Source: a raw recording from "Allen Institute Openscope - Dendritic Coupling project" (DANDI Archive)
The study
Awake head-fixed mice, free to run on a wheel, watch Gabor-patch sequences and natural movies. They are habituated to these, and the patterns are violated in later sessions. A dual-beam two-photon mesoscope records two depths at once, to ask whether coupling between apical dendrites and somata depends on how well visual input matches predictions.

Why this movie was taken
It is one excerpt of many, not chosen for what it shows, from a session with movies in their habitual forward direction only. Male mouse 690226 (Cux2-CreERT2;Camk2a-tTA;Ai93, 149 days), primary visual cortex; layer 2/3 pyramidal neurons express GCaMP6f (brighter when calcium rises). Left: nominal depth 52 µm, aimed at apical dendrites, may include upper somata. Right: 186 µm, aimed at cell bodies. Contrast is fixed but separate per panel; a bright cell can ghost at the same spot in the other panel. 160 frames over 50.11 s (about 0.3 s each), 3 raw frames averaged, motion-corrected and denoised; scale not recorded. Forward movies: 'flower' 0.7-9.8 s, 'worms' 10.8-19.8, 'flower' 20.8-29.8 and 30.8-39.8, 'Touch of Evil' 40.8-49.8; blank screen for 1 s between. Recorded running speed 0 cm/s throughout.

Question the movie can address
Which structures at each depth change in brightness, when, and is there any relation to the movies or between the planes?

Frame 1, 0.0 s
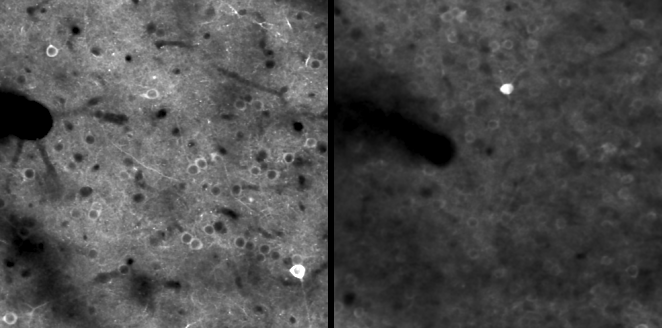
Layer 2/3 pyramidal neurons collect visual input on basal dendrites near the soma and contextual, largely feedback input on apical tufts reaching toward the brain surface. Spikes and dendritic events open calcium channels, and GCaMP6f brightens as calcium binds, rising in tens of milliseconds and decaying over hundreds, so each 0.3 s frame blurs individual spikes. The experiment probes whether apical dendrites and cell bodies stay coupled when visual input matches what the mouse has come to expect; here every movie is the habitual one.

This moment precedes the first movie, and the mouse is still. Most neurons look near resting calcium: their cytoplasm forms thin rings around dark nuclei, which the indicator normally does not enter. The shallow plane is not purely dendritic. Many somata sit in bright neuropil, with a few thin processes that are probably dendrites, so it likely reaches upper layer 2. Dark, unlabelled blood vessels cross both planes, the largest shadowing its surroundings.

One shallow soma and one deep soma are intensely bright. The shallow one keeps a dimmer nucleus and sends out a process; the deep one looks filled. Either could be firing strongly or simply be rich in indicator, possibly unhealthy; only change over time can tell.

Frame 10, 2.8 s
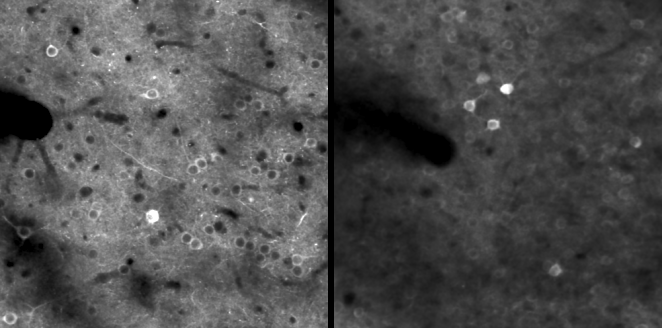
Sparse layer 2/3 activity follows the start of 'flower' at 0.7 s: individual neurons load with calcium while most neighbours stay near rest. The bright shallow soma was active, since it fell to a ring by 0.6 s, before the movie began, and was near rest by 1.3 s, as calcium was pumped out and GCaMP6f released it. The deep bright soma has barely changed, favouring heavy indicator load or poor health, though sustained firing remains possible.

At 1.6 s another shallow soma brightens, and by 1.9 s it is intense with processes faintly lit around it, probably from a spike burst; it stays bright at 2.8 s. In the deep plane, three neighbouring somata rise gradually from 1.9 to 2.8 s, suggesting continued firing, perhaps from shared input. Their lag makes movie content a likelier drive than onset, but one presentation cannot separate this from spontaneous firing.

A long shallow dendrite brightens at 1.3 to 1.6 s together with several scattered distant segments, then all fade by 1.9 s, so one widely branching tuft or synchronized neurons may be involved. Another segment lights at 2.5 to 2.8 s. None can be traced to a deep soma, so coupling is unproven.

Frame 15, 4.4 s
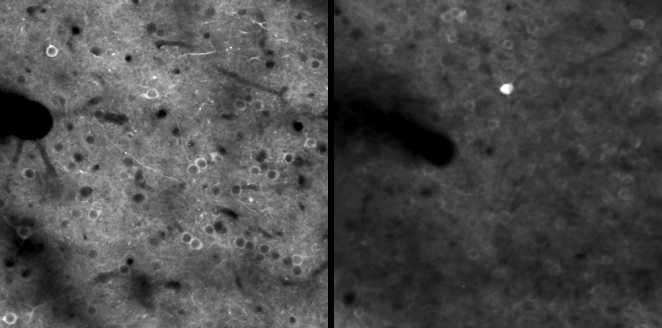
The active neurons of the first 'flower' presentation fall quiet, and activity passes to others. The bright shallow soma dims through 3.2 and 3.5 s and by 3.8 s merges with the neuropil, as expected when firing stops, calcium is pumped out and GCaMP6f releases it. Over the same frames the three neighbouring deep somata, and a fourth farther away, fade nearly together. That shared ending favours a common input being withdrawn, though whether the movie set it remains open. The bright deep soma still does not change, which further favours indicator overload.

A shallow neuron beside a vessel shadow now brightens in soma and several dendrites together, peaking near 3.5 s and fading by 4.1 s. Spikes invading its dendrites probably explain this, but the frames cannot show which compartment led.

Meanwhile another shallow dendrite lights from about 3.5 s and stays bright while the deep somata are quiet. Its parent may lie outside both planes, or the event may be local.

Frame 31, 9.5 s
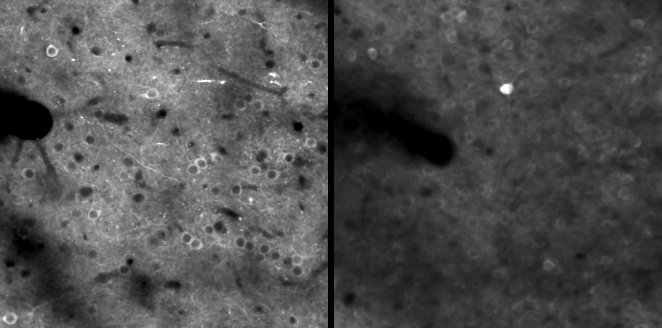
Deep in 'flower', layer 2/3 activity passes between small sets of neurons rather than recruiting the whole population, consistent with selectivity for changing movie content, though one presentation cannot exclude spontaneous firing. In the deep plane, one soma beside the large vessel and one near the tissue edge are bright around 5.0 to 5.4 s and fading at 6.0 s; a distant one builds from 6.0 to 6.9 s and is nearly back to rest by 7.9 s.

At 8.2 to 8.5 s the first plausible cross-plane pairing appears: a deep soma brightens as several branches of an apical tuft flare roughly above it. The branches peak at 8.5 s and the soma at 8.8 s; by 9.5 s the branches are mostly dark while the soma remains partly lit. Their different shapes and the tuft's earlier decay argue against ghosting. Backpropagating spikes or dendritic spikes driving the soma could explain this, but both begin in the same frame and no trunk connects them.

The shallow dendrite lit since about 3.5 s stays bright at 5.4 s and is dark by 6.0 s. New dendritic segments flare at 9.1 to 9.5 s without an obviously active soma beneath, so they may belong to an out-of-plane neuron or reflect local dendritic spikes.

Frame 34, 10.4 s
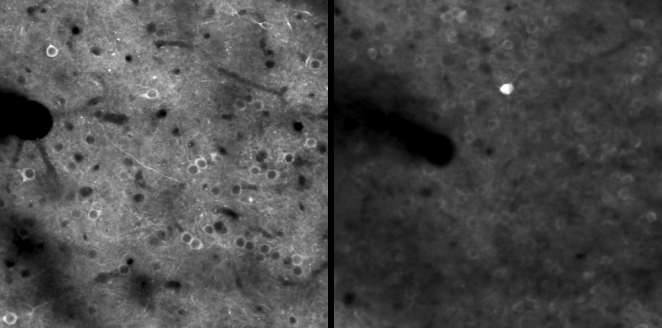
As 'flower' gives way to the blank screen at 9.8 s, layer 2/3 loses some of its common drive, while individual activity changes hands rather than stopping. The neuropil, the summed signal of many fine processes, dims by a few per cent in both planes from 9.8 to 10.4 s. The dendritic segments lit at 9.5 s dim together by 9.8 s and are almost gone by 10.1 s, about what GCaMP6f shows after one brief calcium event. Their shared decay suggests branches of one neuron weaving through the plane, though no parent soma is visible.

Another group of shallow dendrites strengthens from 9.8 s, about when the movie ends, and remains bright at 10.4 s. A deep soma to one side of it brightens at 9.8 to 10.1 s, then fades while the dendrites stay lit, so that pairing is weak.

From 9.8 to 10.1 s, a shallow soma near the large vessel brightens with short processes, as does a different deep soma; both persist. They could be offset responses, late responses to the movie's ending, or spontaneous firing, until later movie endings can be compared.

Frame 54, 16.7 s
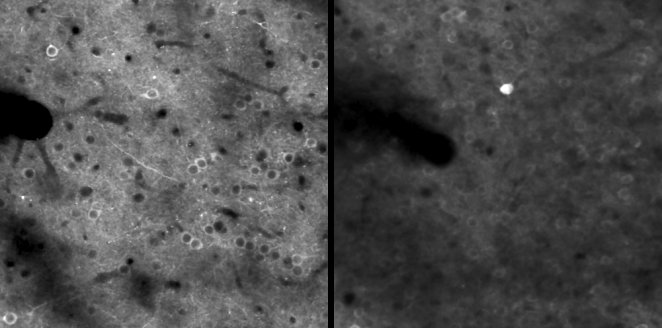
Soon after 'worms' begins at 10.8 s, dendrites spread widely through the shallow plane load with calcium together, while no deep soma visibly lights with them. From 11.3 to 11.7 s the long dendrite first seen at 1.3 to 1.6 s, its side branch and many distant, partly beaded segments flare; by 12.6 s all have dimmed. At 13.6 to 13.9 s the long dendrite and several of the same segments return more weakly, then fade by 14.5 s. That repeated membership favours branches of one neuron, though synchronized neighbours remain possible. Backpropagating spikes from an out-of-plane soma or a widespread dendritic spike could explain it. Both the weak first event and this flare began within about 0.6 s of a movie's start, which fits an onset response; the return at 13.6 s shows these branches can also activate mid-movie.

A deep soma at the tissue edge brightens at 13.6 s, with short processes, and fades by 16.7 s. It was silent during the stronger dendritic event, so it is a weak parent candidate.

The shallow soma and dendrites active around the blank quiet by 11.3 s, keeping an offset response possible but unproven.

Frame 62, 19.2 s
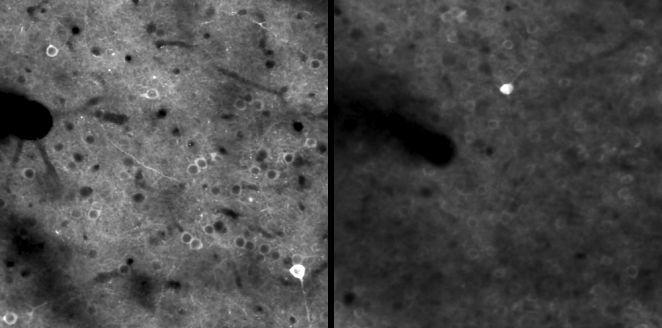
Late in 'worms', one upper-layer neuron moves from rest into strong, sustained calcium loading, most likely through repeated spiking. It is the same neuron that was bright as the recording opened, so it bursts at intervals with long silences between. Its soma is an ordinary ring until 17.6 s, brightens slightly at 18.0 s, rises steeply by 18.3 s and is intensely bright at 18.9 and 19.2 s. A build-up over several frames suggests that successive spikes add calcium faster than the cell removes it. Its touching neighbour stays near rest, so the drive is selective even between adjacent cells. The first burst came before any movie, so content is not needed to drive it.

A thin process, probably a dendrite, lights with the soma, consistent with spikes invading it, though which led is unresolved. By 19.2 s the process has dimmed somewhat while the soma stays bright; thin processes usually clear calcium faster. The faint ring at the matching spot in the deep plane is probably a ghost, not coupling.

Earlier, at 17.0 s, another shallow soma and several distant dendritic segments flare together and are gone by 17.6 s, suggesting brief, coincident activity without an obvious deep partner.

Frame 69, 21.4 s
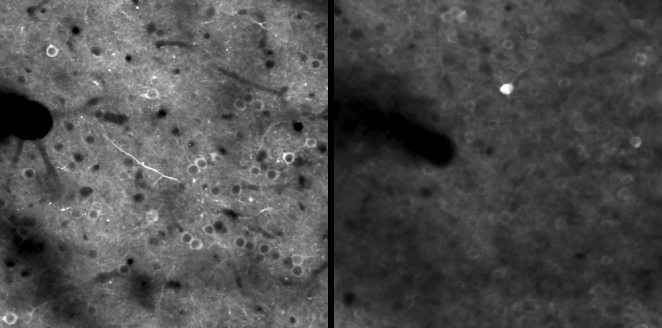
The same widespread set of dendrites loads with calcium again, more evidence that these are branches of one neuron's apical tuft, though synchronized neighbours remain possible. The long dendrite, its side branch and scattered, partly beaded segments rise together at 19.5 s, stay bright from 19.9 to 20.8 s with a maximum near 20.5 s, then fade; most beaded segments are weak by 21.1 s, while the long dendrite is still partly lit at 21.4 s. That plateau outlasts a single brief GCaMP6f transient, so repeated backpropagating spikes or a prolonged dendritic event is likely. The rise starts before 'worms' ends at 19.8 s and peaks during the blank, so it is neither a pure offset nor an onset response. No deep soma lights with it, leaving the parent unidentified.

The strongly loaded shallow soma dims to a still-bright ring at 19.5 s and nears rest by about 20.5 s, so its firing probably stopped around when the tuft became active.

After 'flower' returns at 20.8 s, one deep soma brightens at 21.1 s; another deep soma and two shallow somata follow at 21.4 s. Movie drive is possible, but spontaneous firing is not excluded.

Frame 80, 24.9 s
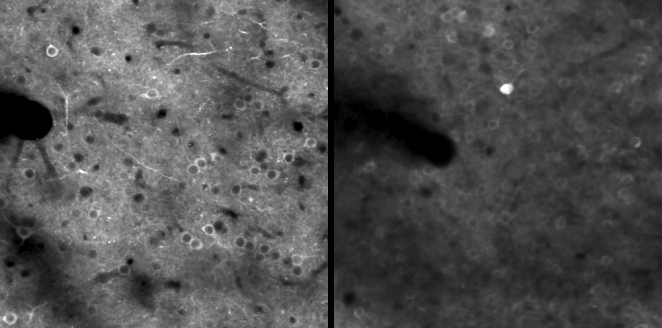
Layer 2/3 replays much of its first 'flower' sequence, the best evidence so far that movie content drives these neurons. A shallow soma is intensely bright at 22.1 and 22.7 s and nearly gone by 23.6 s. Clustered deep somata peak at 22.4 to 22.7 s, and a distant deep soma, lit since 21.4 s, fades after 22.7 s. The vessel-shadow neuron then loads calcium in soma and dendrites at 23.3 to 23.6 s, subsiding by 24.3 s. These cells match the earlier ones in place, order and delay from onset, within about half a second. Spontaneous firing is now less likely; another 'flower' could test this.

The widespread dendritic set empties by 22.1 s and returns weakly at 22.7 to 23.0 s. Most members reach about a quarter of their earlier peak, but one beaded branch brightens far more strongly, so it can be engaged partly independently: a separate neuron or an unevenly invaded tuft.

By 24.9 s other shallow dendrites strengthen, including a branch beside the large vessel and the dendrite lit from about 3.5 to 5.4 s in the first 'flower', at a similar delay. A deep soma also brightens roughly below one of them, but no trunk links them.

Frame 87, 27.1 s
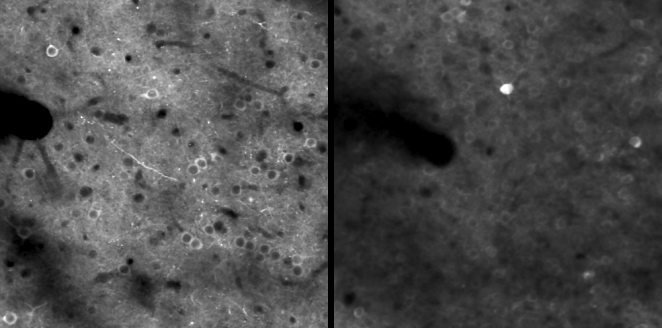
Mid-'flower', one dendritic branch is active before its apparent sisters, and the strongest cross-plane pairing so far appears. The shallow segment already bright at 24.9 s stays lit alone until 25.2 s; at 25.5 s two branches that seem to meet it join, with a segment near a small vessel. All are brightest at 25.5 to 25.8 s and nearly dark by 26.5 s. A deep soma lying roughly below the fork, dark while the first segment was lit alone, brightens with the sister branches at 25.5 s, peaks at 25.8 s and fades with them. Its ring shape rules out a ghost of the branches. A branch-restricted event followed by somatic spikes invading the whole tuft fits well. In the first 'flower' this segment lit at about the same delay, but without its sisters or this soma. Two crossing dendrites from different cells could still look similar, and no trunk shows.

The deep soma at the tissue edge also peaks at 25.5 s, but it has been active on and off since 21.4 s, so it is a weak partner. Another deep soma and two short shallow streaks flash together at 25.2 to 25.8 s, once.

Activity then moves on: a dendrite crossing the vessel flares at 26.5 s, and the long dendrite brightens weakly at 27.1 s with some of its usual segments.

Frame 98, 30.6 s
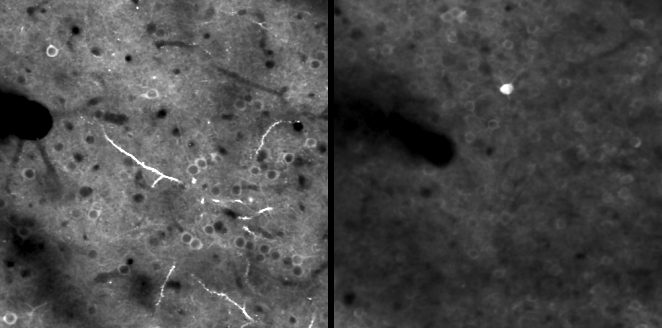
Late in 'flower', layer 2/3 briefly quiets and then replays a late part of its first sequence. The long dendrite and two deep somata subside after 27.1 s. At 28.7 s a curved dendrite with a side branch and the nearby shallow soma ring brighten together; at 29.0 s several distant segments follow, with one deep soma near the vessel, and most have faded by 29.6 s. The distant segments are those lit at 9.1 to 9.5 s, now 8.2 s after onset against 8.4 to 8.8 s before, so movie drive reaches beyond the opening scene. The tuft-and-soma pair of 8.5 s does not return.

From 30.3 s, during the blank, the widespread dendritic set is intensely loaded again: long dendrite, side branch and scattered segments, with no deep soma lighting. Return of the same members supports one tuft or tightly coupled neighbours. Its strong events now fall near all four starts of a movie (1.6, 11.7, 20.5 and 30.6 s), but the last two peaked in the blank before it. An onset response cannot explain those, so a state that shifts around the blank, such as arousal, or expectation of the next movie is a better guess.

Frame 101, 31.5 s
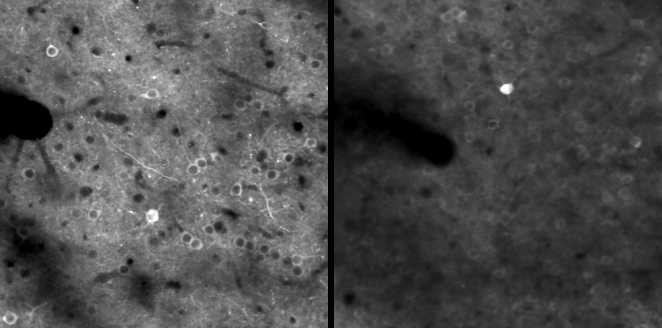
As the third 'flower' begins at 30.8 s, the widespread dendritic set clears its calcium and a shallow neuron fires, most likely in a burst. The set's scattered, beaded segments mostly fall to about a third of their peak by 30.9 s and are almost gone by 31.2 s, whereas the long dendrite still holds over half at 30.9 s and remains faintly lit at 31.5 s. A thicker branch probably clears calcium more slowly because it has less membrane per volume; a larger calcium load or weak continuing activity could also explain it. The parallel decline fits a single event ending, without proving one tuft.

The shallow soma, inconspicuous at 31.2 s, is intensely bright at 31.5 s, with short lit fragments nearby that are probably its dendrites. Another soma's ring brightens with a thin curved dendrite close to it, the same pair that lit at 28.7 s, so the dendrite probably belongs to that cell. The first soma's rise comes 0.7 s after onset, close to the two shallow somata noted 0.6 s into the second 'flower', and it is one of those cells, so early replay is likely. No deep soma clearly joins them.

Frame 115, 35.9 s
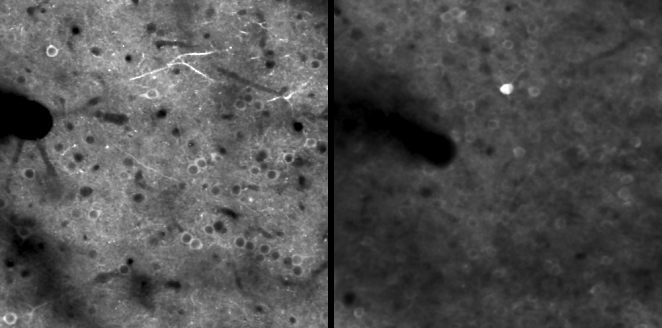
The third 'flower' passes the test: the opening sequence recurs a third time, so repeated visual drive is now the most likely explanation. The shallow soma stays intensely loaded from 31.5 to 33.1 s and is nearly gone by 33.7 s. In the deep cluster one soma is strong by 32.1 s and its neighbour about 0.3 s later, peaking at 32.5 to 32.8 s; both have faded by 33.7 s, so responses are staggered within the cluster. A second shallow soma joins at 32.5 to 32.8 s, and the vessel-shadow neuron again loads soma and dendrites at 33.1 to 33.7 s.

Two deep somata at the tissue edge brighten at 34.4 s, then subside. In the shallow plane the forked dendrite repeats its two-step event: its upper branch lights alone at 34.4 s, weakens by 35.3 s, then joins its sister branches and the segment near a small vessel at 35.6 to 35.9 s, about 0.4 s later relative to onset than before. The deep soma below the fork again stays dark while the upper branch is alone and brightens only with the sisters, peaking at 35.9 s. A second matching co-activation strengthens this pairing: local input to one branch, then somatic spikes invading the rest, is plausible. Shared visual drive to two cells remains possible.

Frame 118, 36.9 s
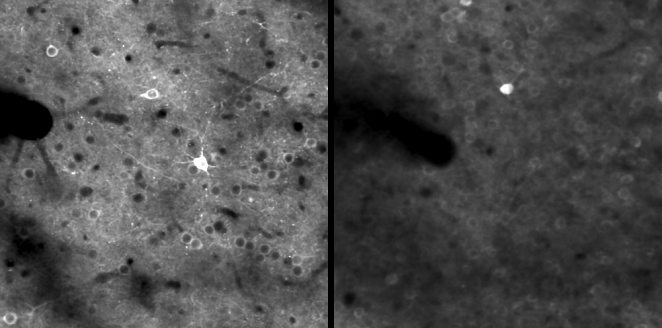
A shallow neuron moves from rest to very strong calcium loading within about 0.6 s, most likely through a spike burst. Its ring is ordinary at 36.2 s, clearly brighter at 36.6 s and intense by 36.9 s, with several short dendrites lit around it. Backpropagating spikes would fill proximal dendrites this way, though soma and processes brighten too closely together to show which led. Its touching neighbour stays near rest, so this is selective recruitment. The cell fired weakly at 17.0 s during 'worms' but not at this delay in the earlier 'flowers', so it may not be movie-locked. The second shallow soma active at 32.5 s brightens again with its process.

The branched dendrites dim together from 36.2 s and are nearly dark at 36.6 s, and the deep soma below the fork fades with them, consistent with one brief event. A beaded dendrite crossing a vessel then brightens about 5.8 s after onset, close to the 26.5 s event, so replay is plausible. A deep soma at the margin of the field also replays: it brightens at 36.6 to 36.9 s, 6.1 s after onset, having peaked at 6.9 and 27.1 s, 6.2 and 6.3 s after the earlier onsets. Another deep soma flares at 36.2 s and subsides by 36.9 s, without an evident dendritic partner.

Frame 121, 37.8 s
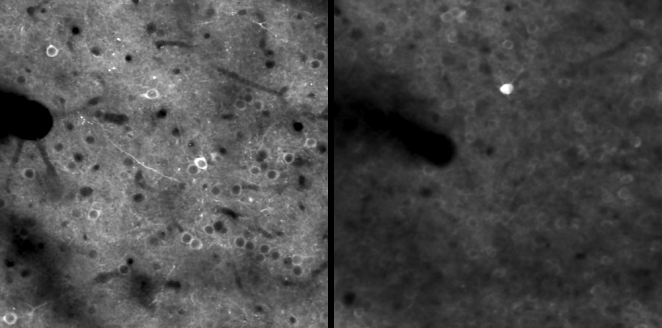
The strongly loaded shallow neuron stops firing, or nearly so, and clears its calcium in a compartment-dependent order. Its soma stays intense at 37.2 s while its dendrites begin to weaken; by 37.5 s most of them are faint, and by 37.8 s the soma is again a ring around a darker nucleus, though still bright. Thin dendrites have more membrane per volume, so pumps probably empty them sooner. The second shallow soma also dims after 37.2 s, and the dendrite crossing the vessel has faded by 37.5 s.

As these fall, the long dendrite strengthens through 37.5 and 37.8 s, joined by beaded fragments near the large vessel and a few scattered ones. Its rise while the nearby soma declines argues against that cell being its parent. At 7.0 s after onset, this is within a second of the 27.1 s event, making movie-linked recurrence possible. No deep soma clearly rises with it, so local dendritic activity and an out-of-plane parent both remain possible.

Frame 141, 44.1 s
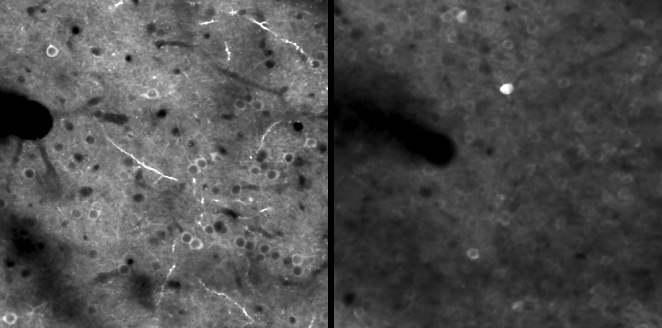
The end of 'flower' replays once more, and then the widespread dendritic set fires two strong calcium events about 3 s apart. Two short segments lit at 9.1 to 9.5 and 29.0 s return at 39.1 to 39.4 s, and the shallow soma near the large vessel rises from 39.1 s and peaks at 40.0 s. Because it rises before the movie ends at 39.8 s, it is not purely an offset response, and the late scene may drive it.

The set is quiet through 40.3 s, then its long dendrite, side branch and distant segments are strongly loaded by 40.7 s, about when the blank ends, and peak at 41.0 s, too early for a clean response to the onset of 'Touch of Evil'. By 43.2 s all have recovered, yet at 44.1 s much of the set is bright again.

Membership shifts: one beaded branch is weak in the first event, strengthens as the rest dim at 41.9 to 42.2 s, then joins fully at 44.1 s with other distant dendrites. Several synchronized neurons, or one tuft engaged unevenly, could explain this. 'Worms' also brought an early flare and a second about 2 s later.

A deep soma is bright from 41.6 to 43.2 s, between the flares. Another brightens at 44.1 s but was silent in the first event, making it a weak parent candidate.

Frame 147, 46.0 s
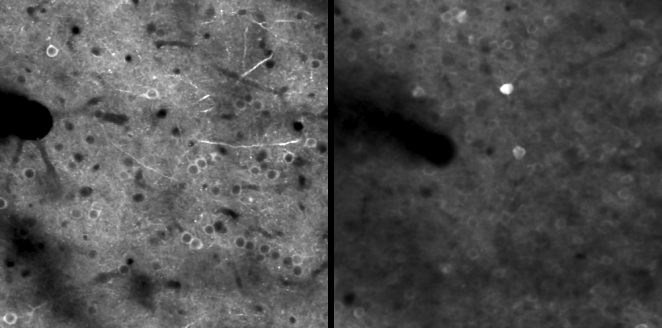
The widespread dendritic set clears its calcium, and after a short lull a different group of shallow dendrites activates. The beaded segments and the long dendrite fall together to about a third of their 44.1 s level by 44.4 s and are near rest by 44.8 s; this smaller event shows no slower clearance in the long dendrite, so its lag after stronger events may depend on calcium load. The deep soma that lit with the set at 44.1 s dims alongside it, but its earlier silence still makes it a weak parent.

A straight oblique branch and two short segments strengthen at 45.7 s and are bright at 46.0 s. Another long, smooth dendrite goes from barely visible to intense in that single frame step, suggesting near-synchronous spikes or a broad dendritic event.

One deep soma, roughly below an end of this dendrite, rises from 45.1 s, peaks at 45.4 to 45.7 s, then eases as the dendrite flares. That lead is too long for backpropagation of the same first spikes, so position alone does not show coupling. A second deep soma near the vessel brightens in step, but lies well to one side. 'Touch of Evil' plays only once, so movie-locking cannot be tested.

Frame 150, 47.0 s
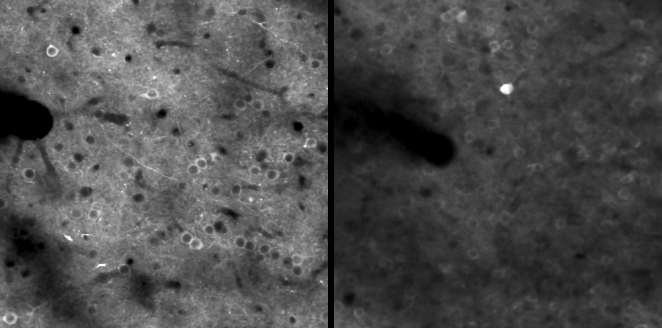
The shallow dendrites that flared together stop taking in calcium and empty almost in step, while both candidate deep partners fade ahead of them. The long smooth dendrite and the oblique branch stay bright through 46.3 s, weaken clearly by 46.6 s and leave only traces at 47.0 s, and the two short segments follow the same course. That shared decline fits the end of one event, either in a single tuft or in synchronized neurons.

By 46.3 s, while the dendrites are still at full brightness, the deep soma near the vessel has fallen below half its peak and the one roughly below the dendrite to about a third. Thin dendrites usually clear calcium before their soma, so this reversed order further weakens both pairings, although local dendritic activity could outlast somatic spiking.

Activity passes on: short segments beside a vessel shadow at the far side of the shallow plane appear at 46.6 s and are intense by 47.0 s. Two adjacent deep somata brighten modestly over the same frames but lie far away, suggesting coincidence or shared drive rather than soma-to-dendrite coupling.

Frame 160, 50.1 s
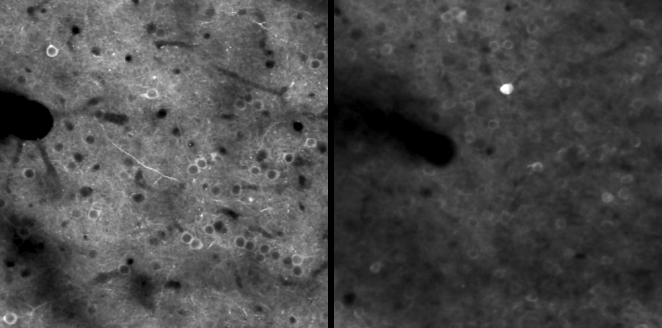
Late in 'Touch of Evil', two deep neurons fire first, and then the widespread dendritic set loads weakly with calcium. One deep soma above the large vessel and another with a short process are bright at 48.5 s; the first is much dimmer by 49.2 s, while the second fades more slowly and partly recovers at 49.8 s. The long dendrite and scattered beaded segments are lit at 49.2 s, at about a sixth of their strongest level, and dim together to rest by 49.8 s. At 50.1 s the long dendrite and several segments rise slightly again, a new small event rather than slow clearance. Another deep soma is bright with them at 49.2 s, but it lies far from the long dendrite, and no trunk shows.

The 49.2 s event precedes the movie's end at 49.8 s, so it is not an offset response. The set's strongest events fall around the starts of movies, several beginning before the screen changes, and weaker ones come mid-movie, so internal state remains plausible. The persistently bright deep soma shows no event: its core is too bright to judge, but its rim varied by only a few per cent, supporting indicator overload or poor health.

Overall, recurring 'flower' responses are the best evidence for visual drive. Coupling between planes is suggested by one deep soma that twice lit with the forked dendrite, but stays unproven.

